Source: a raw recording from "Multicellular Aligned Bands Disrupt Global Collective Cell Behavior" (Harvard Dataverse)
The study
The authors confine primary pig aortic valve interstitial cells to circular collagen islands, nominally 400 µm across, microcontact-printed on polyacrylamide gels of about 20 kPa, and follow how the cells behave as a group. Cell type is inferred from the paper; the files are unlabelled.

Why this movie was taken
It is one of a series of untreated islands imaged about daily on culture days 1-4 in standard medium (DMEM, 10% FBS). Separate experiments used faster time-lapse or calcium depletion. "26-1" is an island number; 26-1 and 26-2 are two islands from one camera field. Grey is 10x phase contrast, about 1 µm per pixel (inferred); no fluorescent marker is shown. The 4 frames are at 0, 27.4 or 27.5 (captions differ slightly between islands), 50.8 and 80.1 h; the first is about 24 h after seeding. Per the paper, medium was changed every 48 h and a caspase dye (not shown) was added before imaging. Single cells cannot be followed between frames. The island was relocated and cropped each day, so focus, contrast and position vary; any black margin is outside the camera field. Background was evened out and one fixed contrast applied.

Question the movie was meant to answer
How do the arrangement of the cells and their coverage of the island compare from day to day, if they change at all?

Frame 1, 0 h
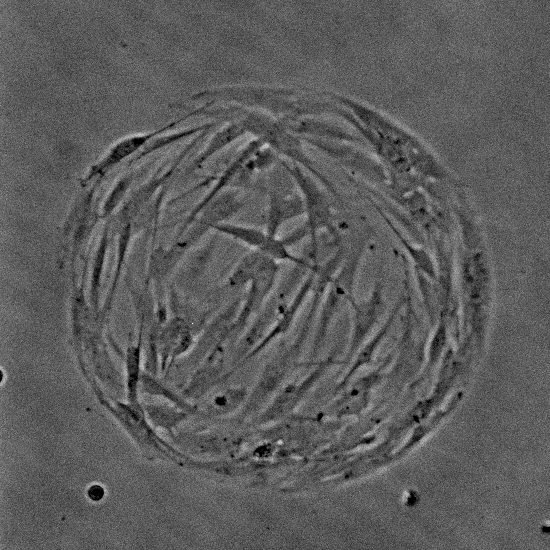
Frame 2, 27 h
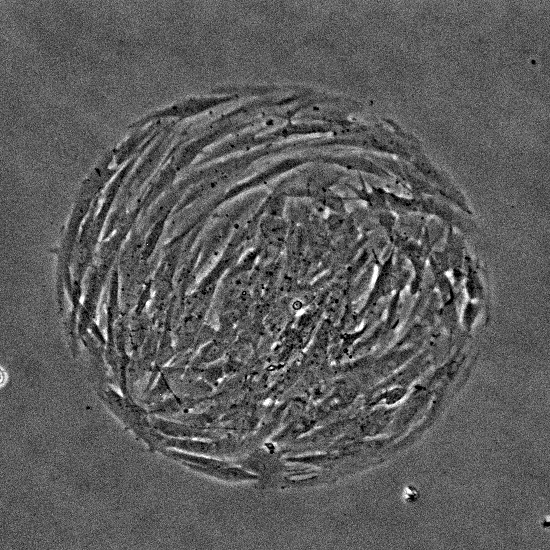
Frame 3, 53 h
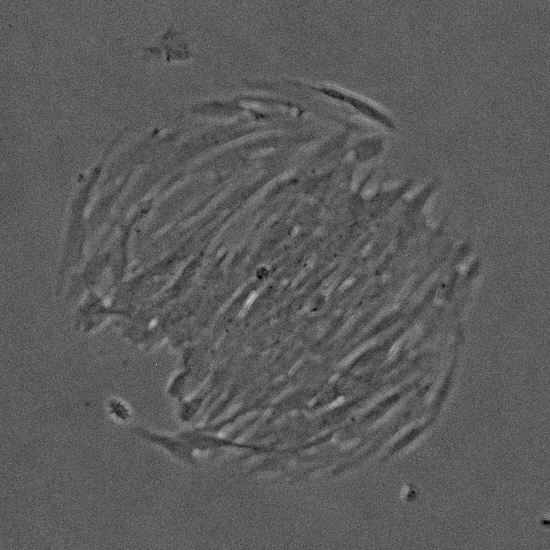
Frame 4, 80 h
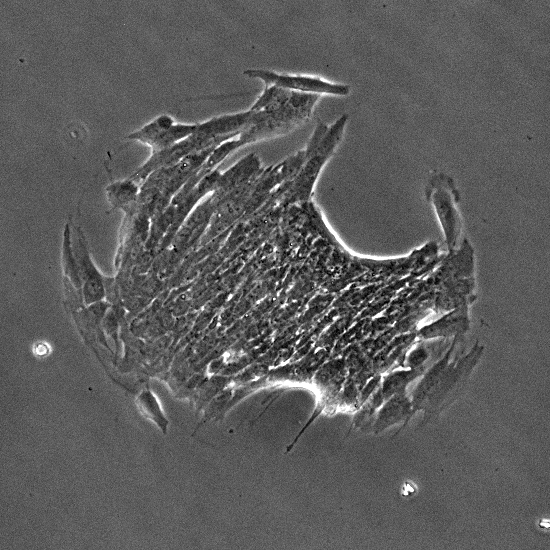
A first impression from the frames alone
Patches of crossing, misaligned cells lie where both bites later open. In the frames, both sites of loss at about 51 h overlap patches that already looked disordered. At the lower left, dark spindles cross at steep angles near the rim at 0 h, and a pale patch with crossing processes lies there at 27 h. At the upper right, slender cells cross over bright patches at 27 h, just inside the point where the long upper rim cells taper out. From established knowledge, a disc of elongated cells that follow the rim but share one interior axis must contain misalignment equal to two +1/2 defects, usually near the ends of that axis. Inference: the layer may fail first at these defects, where cell contacts are poorly matched and stress concentrates. This is more specific than saying the axis meets the rim end-on. Sharper focus at 27 h may exaggerate the patches, and other crossings exist in the island.

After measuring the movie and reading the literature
Cell sheets retreat where their alignment breaks down
On four small round islands of valve cells, seven of the eight spots where the inner and rim cell directions clash on day 2 had a gap in the sheet nearby one to two days later, but these spots are also the ends of the aligned band, so the clash itself is not shown to be the cause.

Valve interstitial cells on a disc line up with the rim, while those inside share one axis. The two patterns clash at the two ends of the axis. The reader noticed that, on island 26-1, the sheet later pulls away at both clashes.

What cannot be tested comes first. These files hold no traction, stress or hourly data, so cause is untested, and defects cannot be separated from band ends on four islands.

What is seen: at 27 h the orientation field of 26-1 has two +1/2 defects, at 42° and 220°; at 51 h the two bites are at about 45° and 209°. Focus and drift do not explain this. The day-1 part is half right: the upper clash is at the top then and reaches the upper right only by 27 h.

I opened the three other islands. Across all four, 7 of 8 defect poles have an automatic notch within 20° at 51 or 80 h, against about three expected (p = 0.007-0.018); before loss the same count is 2 of 8, as chance gives. With one equal vote per island p is 0.02-0.04, and dropping any one of the three good islands gives 0.09-0.14. Island 5-2 alone goes the other way: its lower-right pole stays covered and most notch area lies elsewhere. The lower left of 15-1 was already bare at 0 h, so that loss may mark a weak spot. A late bottom bite on 26-1 is 35-47° from any defect, and a gap-profile test at 51 h gave p = 0.07. This is an association on four islands, not a rule.

Axis ends do nearly as well as defects: 6-7 of 8 poles. Loss opens at the rim while the upper-right core is still covered at 51 h. Local disorder is not a consistent predictor, and a disordered corner of 25-1 survives. I therefore favour end-on pulling by the band, with the defect marking the place (inference).

The source paper could not be opened. Its title concerns aligned bands, and I recall, unverified, an abstract describing raised traction at band endpoints that can detach aggregates. Paired +1/2 defects in discs are known (PMC8767198), and rupture at defects is modelled (PMC13469578). What is left is using 27 h defects as forecasts of rim loss. The decisive test is blind scoring of many islands with traction maps, including islands whose defects lie off the band axis.

No projection or averaging is involved; the images are cropped single-plane phase frames, and pale thin cells can pass for gaps.

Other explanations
1. Band-end traction, the defect being a by-product (about 0.55). For: notch distance and per-island area-weighted distance are nearly equal for axis ends and defects; loss starts at the rim outside the upper-right core; fingers along the axis at the bite edge. Against: pole counts favour defects slightly (7 of 8 against 6-7 of 8; at 51 h 4-5 against 3-4), too few to separate. No force data.
2. Poor contacts or local disorder (about 0.12). For: rim gap follows low 27 h order in 15-1 at 51 h (r = -0.74, p = 0.03). Against: not significant in the other three; the disordered left corner of 25-1 stays covered, though the outline is extended there.
3. Pre-existing weak adhesion or printing. For: the lower left of 15-1 was bare at 0 h, filled at 27 h, bare again later. Against: 26-1 has no notch at 0 h. Could explain 1 of 7 poles.
4. Chance with few islands (about 0.15): n = 4 and leave-one-out is fragile.
5. Focus, mask or registration artefact (under 0.05 for 26-1). Thin pale cells can be read as gaps, as at 290° in 5-2 at 27 h.
6. Medium change or handling could set the timing; does not explain the angles.

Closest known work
Nearest opened: PMC8767198, reviewing Duclos et al.: spindle cells in a disc form two facing +1/2 defects, elastic optimum at 0.669 R. Same: the two poles here (27 h radii about 0.5-0.9 R). Differs: no sheet loss.
- PMC13469578 (opened): a model in which defects concentrate stress and trigger holes at low friction; it cites Sonam et al. (PMC7614076, not openable) for defects before hole formation in MDCK layers on soft gels. Same idea of rupture at defects. Differs: epithelium, spiral flows.
- PMC13274700 (opened): dense fibroblast sheets on PMDS (PDMS slabs) tend to detach from the edges and contract most along the director. Differs: no bites at +1/2 defects.
- PMC10334361 (source, not openable): same islands; recalled abstract reports detachment at band endpoints.
- PMC10112887 (abstract only): links cell extrusion to nematic and hexatic defects.
Left as new: only that 27 h defect positions on these four islands lie near later rim loss.

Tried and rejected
- Hand-picked bite angles (p = 2e-5): not blind; set aside for automatic notches.
- Local order or rim misalignment as a general predictor: significant only in 26-1 (misalignment, 51 h) and 15-1 (both, 51 h); none in 5-2 or 25-1.
- 0 h defects as predictors: not significant (p = 0.09 hand-picked; 0.25 and 0.75 automatic).
- Defects better than axis ends: not established.
- First mask and circle fits were loose; replaced by convex notches at three thresholds. These also pick up bumpy outlines (25° in 5-2 and 15-1, 196° in 5-2) and gain or lose bites with threshold (15-1 at 51 h: 58° or 213°).
- Focus artefact in 26-1 rejected by blur and contrast tests.
- Raw data: single-plane phase images, cropped by hand, background-flattened; no projection or averaging in the stated processing. Day-apart sampling hides the order of events.

